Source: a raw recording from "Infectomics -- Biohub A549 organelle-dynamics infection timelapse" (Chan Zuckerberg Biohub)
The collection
Live A549 human lung adenocarcinoma cells carrying fluorescent reporters are imaged over time by light-sheet fluorescence and label-free microscopy, with or without virus, to follow organelles during infection. With this marker, 4 uninfected fields (A3) and 16 Zika virus fields (MOI 5, B3) were filmed.

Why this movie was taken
It is an uninfected control; no virus or vehicle was added. Left panel: green = TOMM20 (mitochondria), magenta = pAL17, the viral infection reporter. The archive labels the marker G3BP1; TOMM20 is inferred from the plate name and signal pattern. From general knowledge, not the record, such sensors are anchored in the endoplasmic reticulum and enter the nucleus once cut by viral protease. Right panel: label-free phase of the same field, one plane. 67 frames, 30 min apart, 3 to 36 h after the other wells were infected; 0.227 µm per pixel. Fluorescence is a projection that may not span the whole cell depth, at gamma 0.7 and fixed contrast; bright parts can saturate. Bleaching, drift and focus are uncorrected. Fields of one well may overlap.

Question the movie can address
Without virus, how do the mitochondria, the reporter's brightness and location, and the cells' shape, number and behaviour compare over time?

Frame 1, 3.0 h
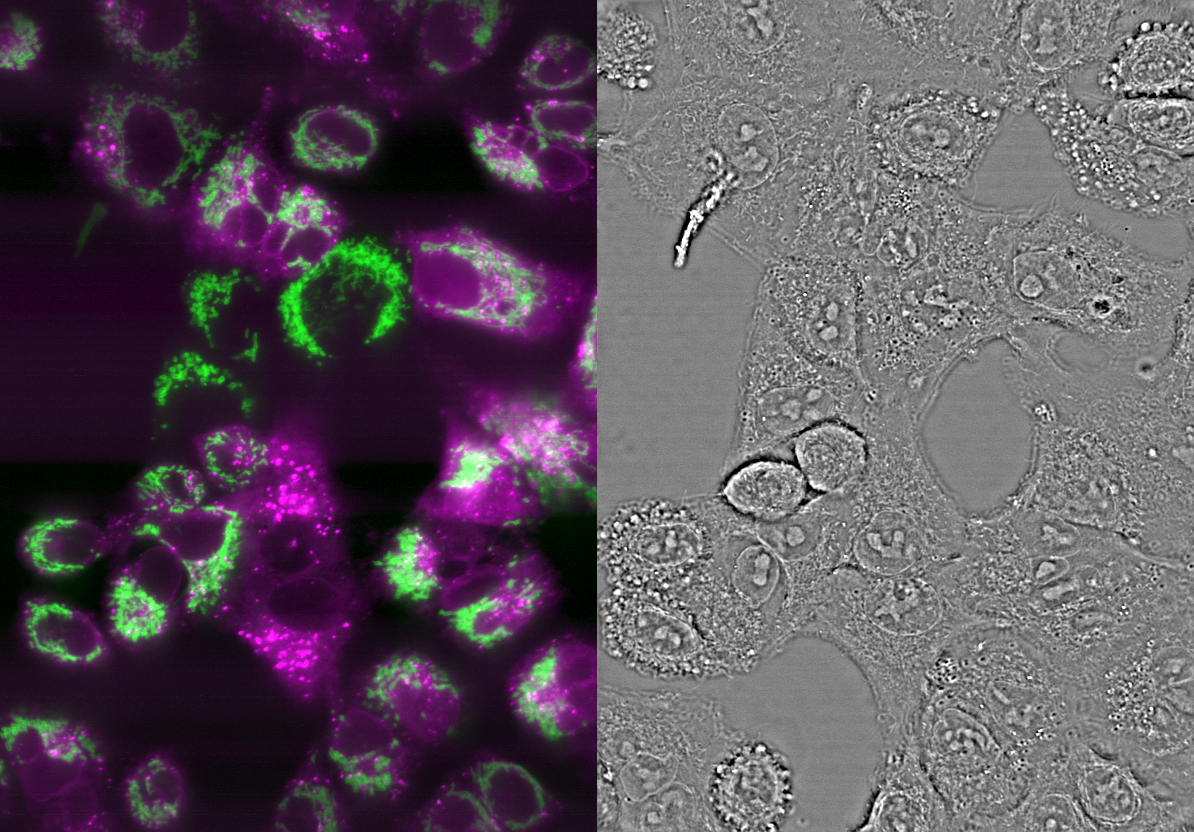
These are A549 cells, an alveolar epithelial cancer line, growing as a patchy sheet with cell-free gaps. TOMM20, a receptor of the outer-membrane import complex, outlines mitochondria, which supply ATP and, in other work, serve as a platform for antiviral signalling. The pAL17 sensor is probably held on the ER until a viral protease cuts it and frees a fragment to enter the nucleus, as in a published flavivirus reporter [PMC9640912]. With no virus here, the movie tests how much mitochondria, sensor and cells change on their own.

At 3 h the sheet looks viable, with spread cells and clear nucleoli. Mitochondria form dense perinuclear networks of threads and short rods, often heaped to one side of the nucleus. Expression is mosaic: some cells show TOMM20 with almost no sensor, while two adjoining cells have abundant sensor puncta and little TOMM20. These puncta, present without infection, may be sensor aggregates or lysosomal cargo. Most nuclei are dark inside a faint sensor rim, as expected for uncut, ER-bound protein. One bright cell has a hazy nucleus, about three quarters as bright as the cytoplasm beside it; without virus, this probably reflects high expression, leakage or out-of-focus ER, and it sets a false-positive baseline. Two small rounded cells pressed together may be recent daughters, though their division was not filmed.

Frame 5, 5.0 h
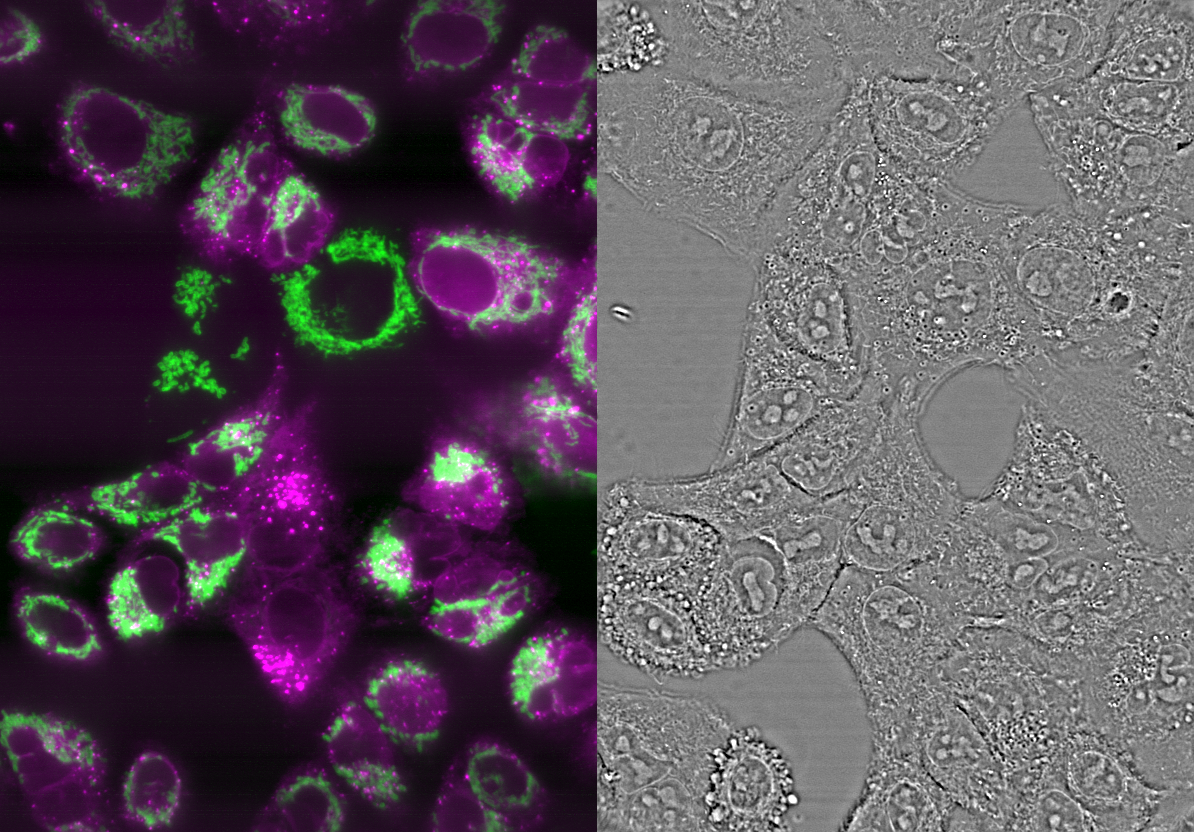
The two small rounded cells have flattened back into the sheet, which strengthens the view that they are recent daughters re-adhering after division. Most of the change came fast: by 3.5 h they had lost their refractile edges and stretched out side by side. Their mitochondria, scattered short pieces around each nucleus at 3 h, gathered into denser perinuclear networks by 4–5 h. In other work, mitochondria fragment for mitosis, then fuse and move back along microtubules, which probably explains this.

The strongly TOMM20-positive, sensor-poor cell closed its mitochondrial crescent into a ring around the nucleus, ordinary repositioning without visible fragmentation or collapse. In the two sensor-rich cells, puncta draw into tighter clusters beyond each nucleus, as expected for inward-transported endosomes or lysosomes.

The bright cell's nucleus remains evenly filled and sharply bounded, still about three quarters as bright as its cytoplasm. Unanchored sensor or ER lying above and below the nucleus could each give this; a freed, nucleus-seeking fragment would be expected to rise above the cytoplasm. Other nuclei show no comparable gain.

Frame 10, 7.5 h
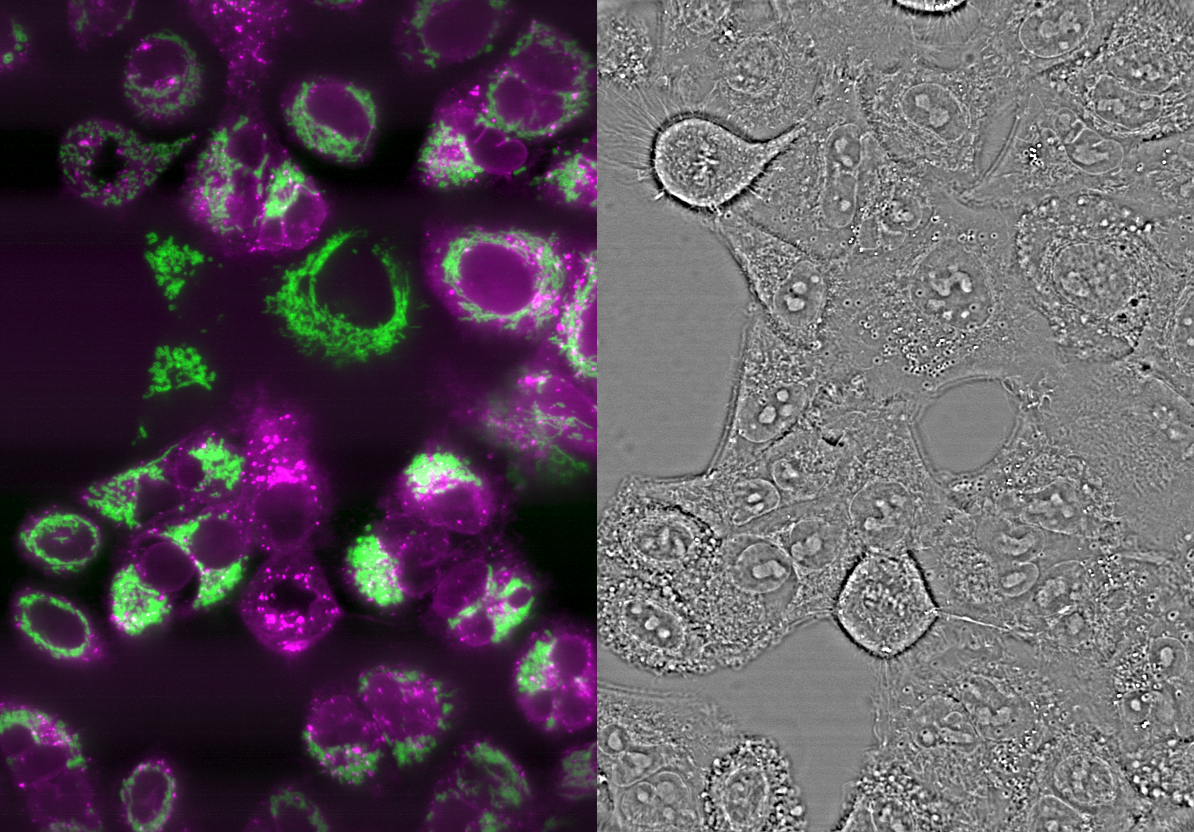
Three cells have rounded up, most likely for mitosis. A flat cell at the upper border goes first, drawing back on a fan of retraction fibres from 6.5 h and rounding by 7.0 h; by 7.5 h it is flattening again, probably as daughters. Between 7.0 and 7.5 h, the large spread cell bordering the biggest gap and the lower sensor-rich cell pulled in abruptly, leaving thin retraction fibres as anchors. Each lost its smooth nuclear outline and now has a dark, irregular centre encircled by sensor puncta. This suggests nuclear envelope breakdown, with organelles excluded from condensed chromosomes and the spindle. TOMM20 in the first of these is now scattered short pieces. No blebbing suggests death, though neither has divided yet. The other sensor-rich cell stayed flat with an intact nucleus.

Neighbours spread over the small upper gap, leaving only a sliver by 7.0-7.5 h, and the central gap shrank to about half its area at 3 h. In the bright-nucleus cell, mitochondria moved around the nucleus, which stayed sensor-filled. The strongly TOMM20-positive cell's ring reopened toward a crescent, so its earlier closure was reversible repositioning.

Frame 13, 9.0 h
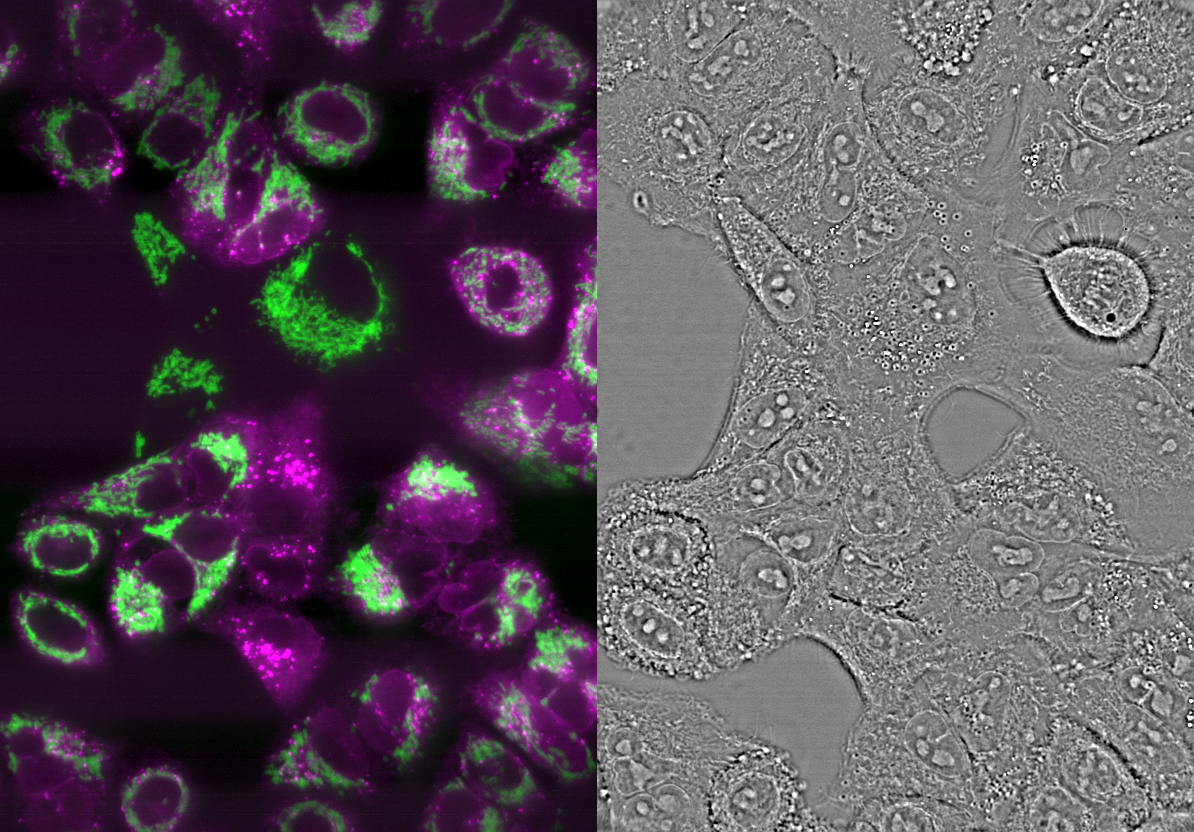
Both rounded cells completed division between 7.5 and 8.0 h, which confirms that they were mitotic. By 8.0 h the upper pair was already spreading on either side of a narrow bridge, while the lower pair was still round and refractile. Both pairs had flattened by 9.0 h, with daughter nuclei visible again and, in the upper pair, TOMM20-positive mitochondria regathered around them. The lower pair's sensor puncta were split unevenly, mostly into the daughter beside the lower gap. Uneven inheritance could therefore add to the mosaic of sensor brightness without infection.

The bright-nucleus cell then entered mitosis. Its nucleus stayed filled through 8.5 h, but by 9.0 h the cell had rounded on retraction fibres, its mitochondria had become short scattered pieces, and its centre had turned dark, falling to about half the earlier nuclear level and a third of the surrounding sensor. In other work the spindle sits in a membrane-free zone packed round by ER [PMC9066052], so most of this cell's sensor is probably still on membranes. A minor soluble pool that dispersed at envelope breakdown remains possible. Whether the daughters' nuclei refill will help to tell.

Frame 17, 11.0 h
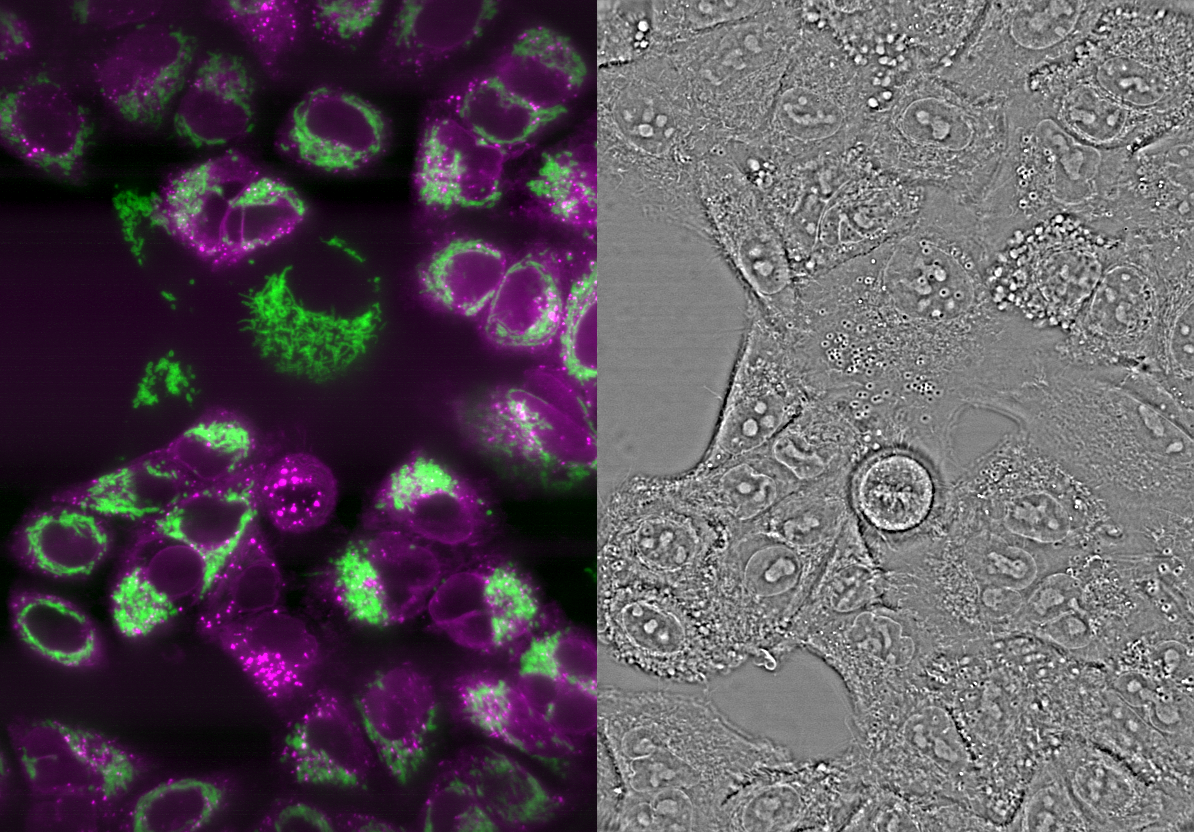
The bright-nucleus cell divided between 9.0 and 9.5 h, and both daughter nuclei had refilled with sensor by 10.0 h. The refilling followed soon after re-spreading and again stopped below the level of the cytoplasm. A soluble sensor pool re-entering through resealed envelopes could do this, and trapping during resealing could contribute. So could ER above the nuclei, because a few mitochondria are also projected across them. The filled look can therefore pass from mother to daughters without virus, enlarging the false-positive baseline; a bright neighbour cut by the field edge has a similarly filled nucleus. The daughters' mitochondria went from scattered pieces to perinuclear networks within about an hour. Refractile surface beads at 10.0 h, still clear on one daughter at 11.0 h, are probably post-mitotic blebs, since both cells keep intact nuclei and networks.

The upper sensor-rich cell, whose partner divided about three hours ago, now enters mitosis. It was flat at 10.0 h, retracting by 10.5 h and spherical by 11.0 h, with sensor puncta around a central chromosome-like pattern, probably prometaphase. Neighbours have also spread over most of the central gap.

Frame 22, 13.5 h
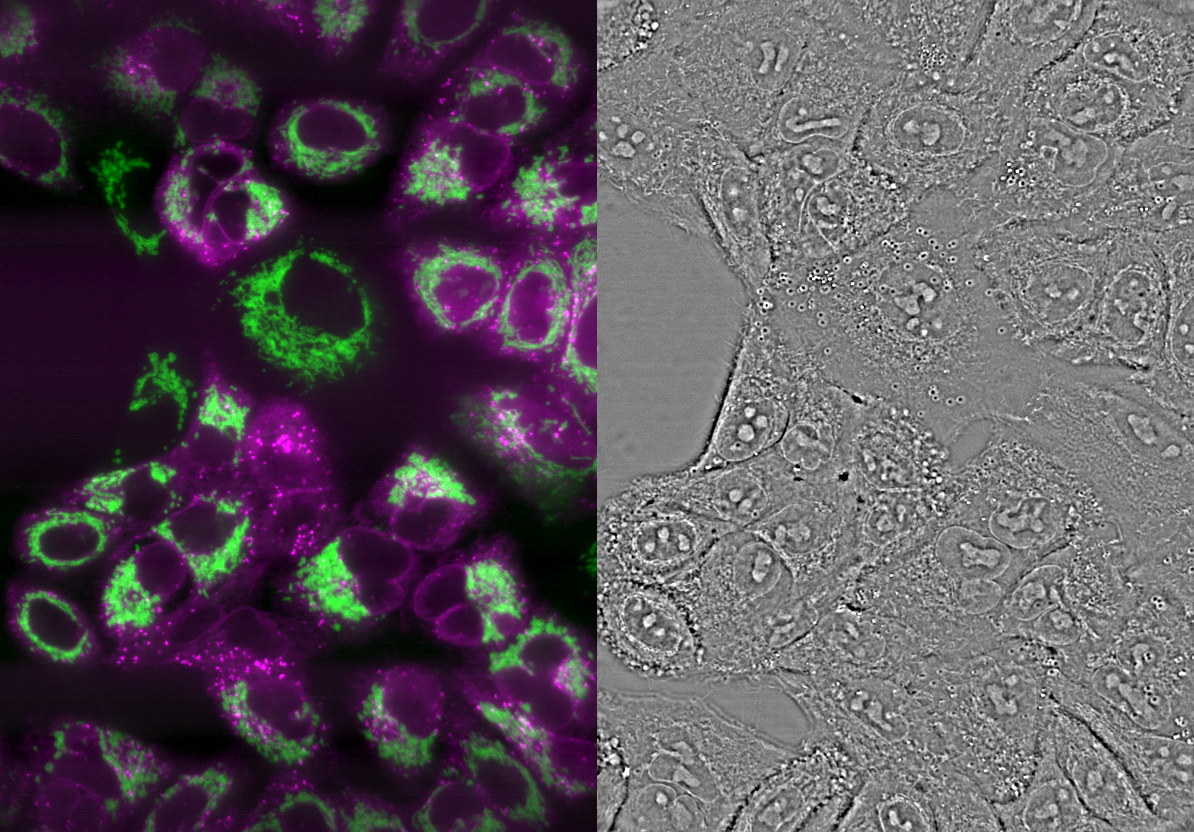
The upper sensor-rich cell finished mitosis between 11.0 and 11.5 h, confirming that it was in prometaphase or close to it. At 11.5 h its two daughters were round, with sensor puncta massed inside each and near the division plane. They had largely flattened by 12.0 h, and nuclei are visible in both by 13.5 h. Both inherited puncta, but the upper daughter looks brighter and has regathered a cluster beside its nucleus, probably through transport toward the centrosome. Their nuclei do not fill like those of the bright-nucleus lineage, so passing through mitosis does not by itself load sensor into nuclei.

The bright-nucleus daughters keep filled nuclei and perinuclear mitochondria. Their surface beads receded by 13.0 h without cell loss, supporting transient post-mitotic blebbing. The strongly TOMM20-positive cell keeps an open crescent, with only a thin strand of mitochondria running round the far side of its nucleus. The lower sensor-rich cells' puncta spread out as the sheet advances into the lower gap, now reduced to a strip. No cell is rounded now, and no other nucleus clearly gains sensor.

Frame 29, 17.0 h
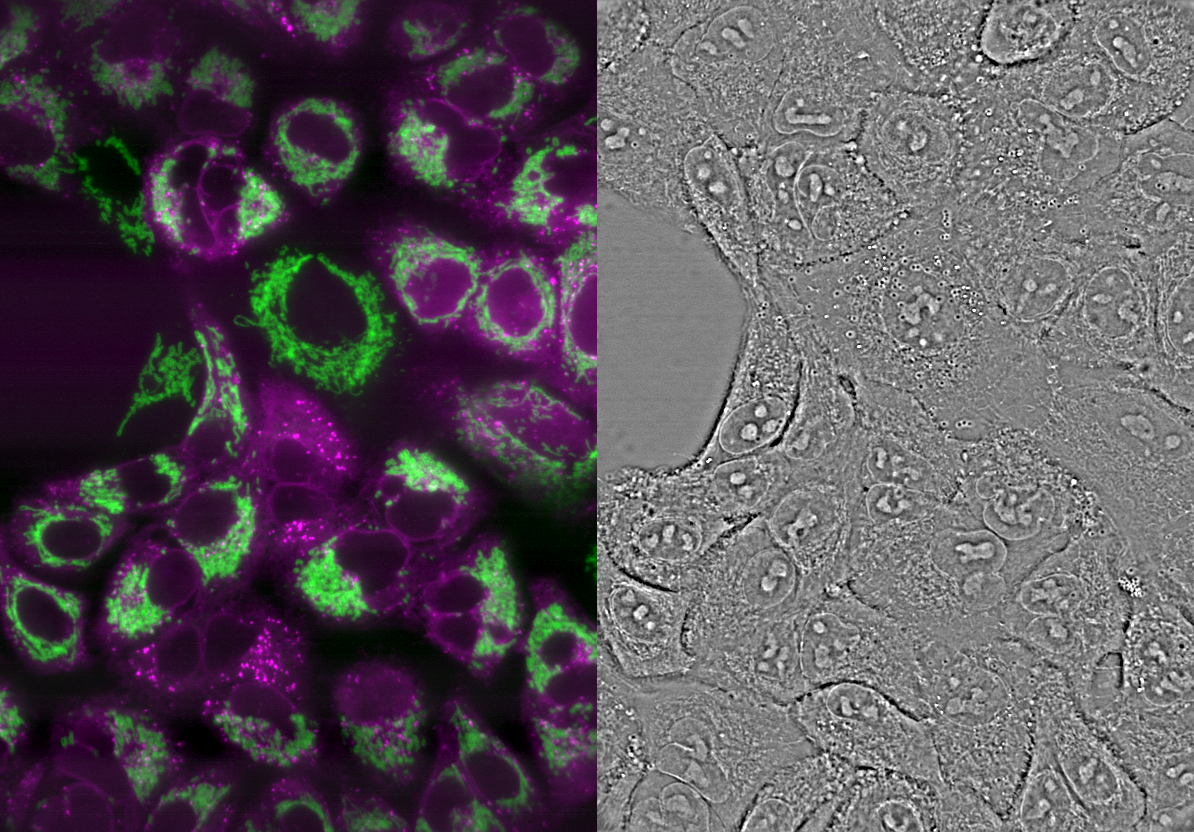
The sheet keeps knitting together. Cells have spread over what remained of the central gap and the lower gap by about 15.5 h, while the large gap barely narrows. Beside that gap, the cell just behind the edge stretches toward the upper group, and its mitochondria change from a compact cap to long, parallel threads between 14.5 and 16 h. They are probably drawn out along microtubules aligned with the cell's axis. The flat cell on the opposite side also disperses its mitochondrial cluster across the cytoplasm by 16.5 h, so network shape follows cell shape without virus. The strongly TOMM20-positive cell's crescent closes into a ring again by 16-17 h.

Both sensor-rich daughter pairs now show dark nuclei with clear sensor rims, consistent with ER-anchored sensor. In the lower pair, puncta stay mostly in one daughter and gather beside its nucleus, so the uneven inheritance has lasted about nine hours. The bright-nucleus daughters and the bright neighbour at the field edge stay filled, and no other nucleus clearly joins them.

A cell at the upper border rounds by 16.0 h, blebs at 16.5 h and is smoother at 17.0 h. Mitotic exit seems likelier than death, but its division is not resolved.

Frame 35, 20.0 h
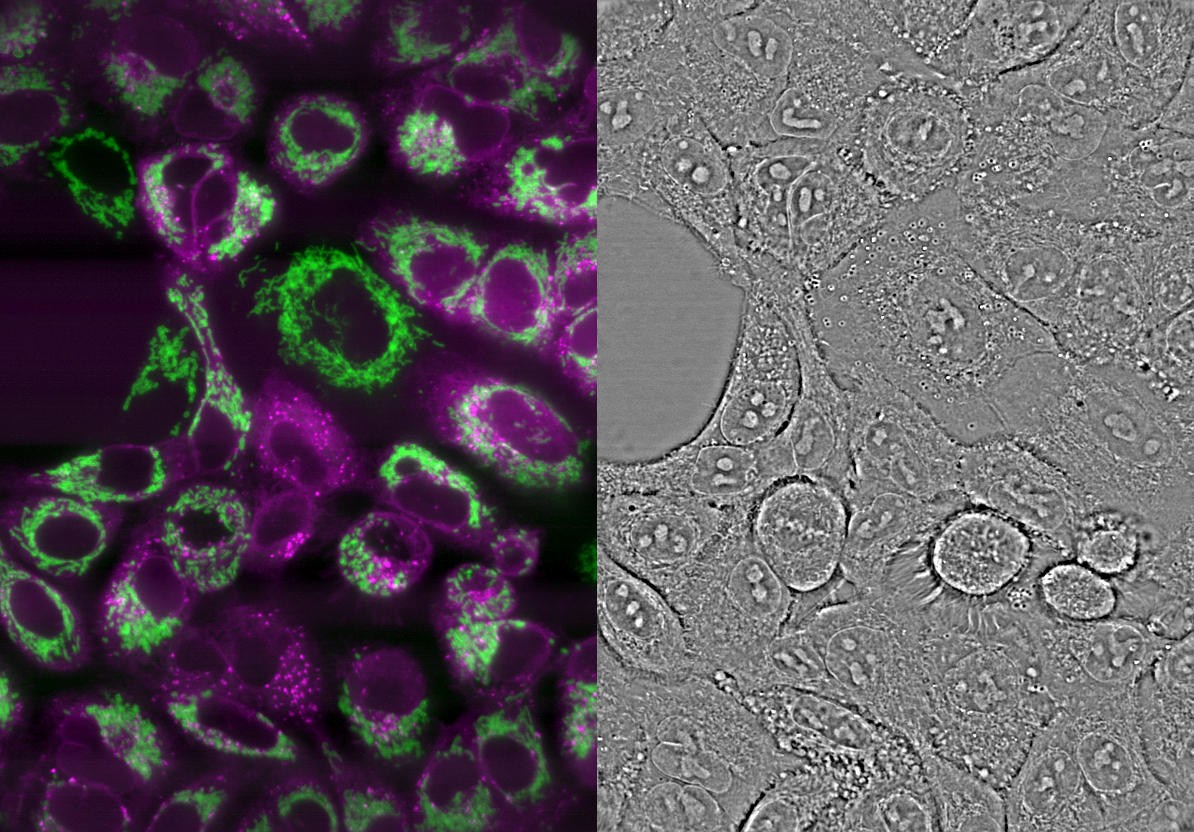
A burst of mitoses passes through the sheet, so uninfected cells keep cycling after most gaps have closed. One cell at the lower field edge rounds at 17.5 h and blebs at 18.0 h. The bright cell at the field edge, whose nucleus was sensor-filled, retracts at 18.5 h, is round with scattered mitochondria at 19.0 h and forms two bodies by 19.5 h; its daughters' nuclei look filled again at 20.0 h. This repeats the bright-nucleus lineage's behaviour in a second cell. In the lower group, a cell with a deeply lobed, or possibly double, nucleus retracts by 19.0 h, rounds by 19.5 h and is two round bodies by 20.0 h, fitting a completed division. The smaller one shows less TOMM20, perhaps through uneven mitochondrial inheritance or because it sits at a different depth.

Two flat neighbours round between 19.5 and 20.0 h. One hangs on retraction fibres, and the other shows a band across its middle, probably a metaphase plate. Both turn compact mitochondrial networks into scattered short pieces within half an hour, as expected if mitotic kinases drive fission.

The upper-border cell has re-spread, supporting mitotic exit over death. The large oval cell beside the bright-nucleus pair now shows clearer nuclear sensor; it was already hazy at 17 h, so better focus may contribute, but it could widen the virus-free baseline.

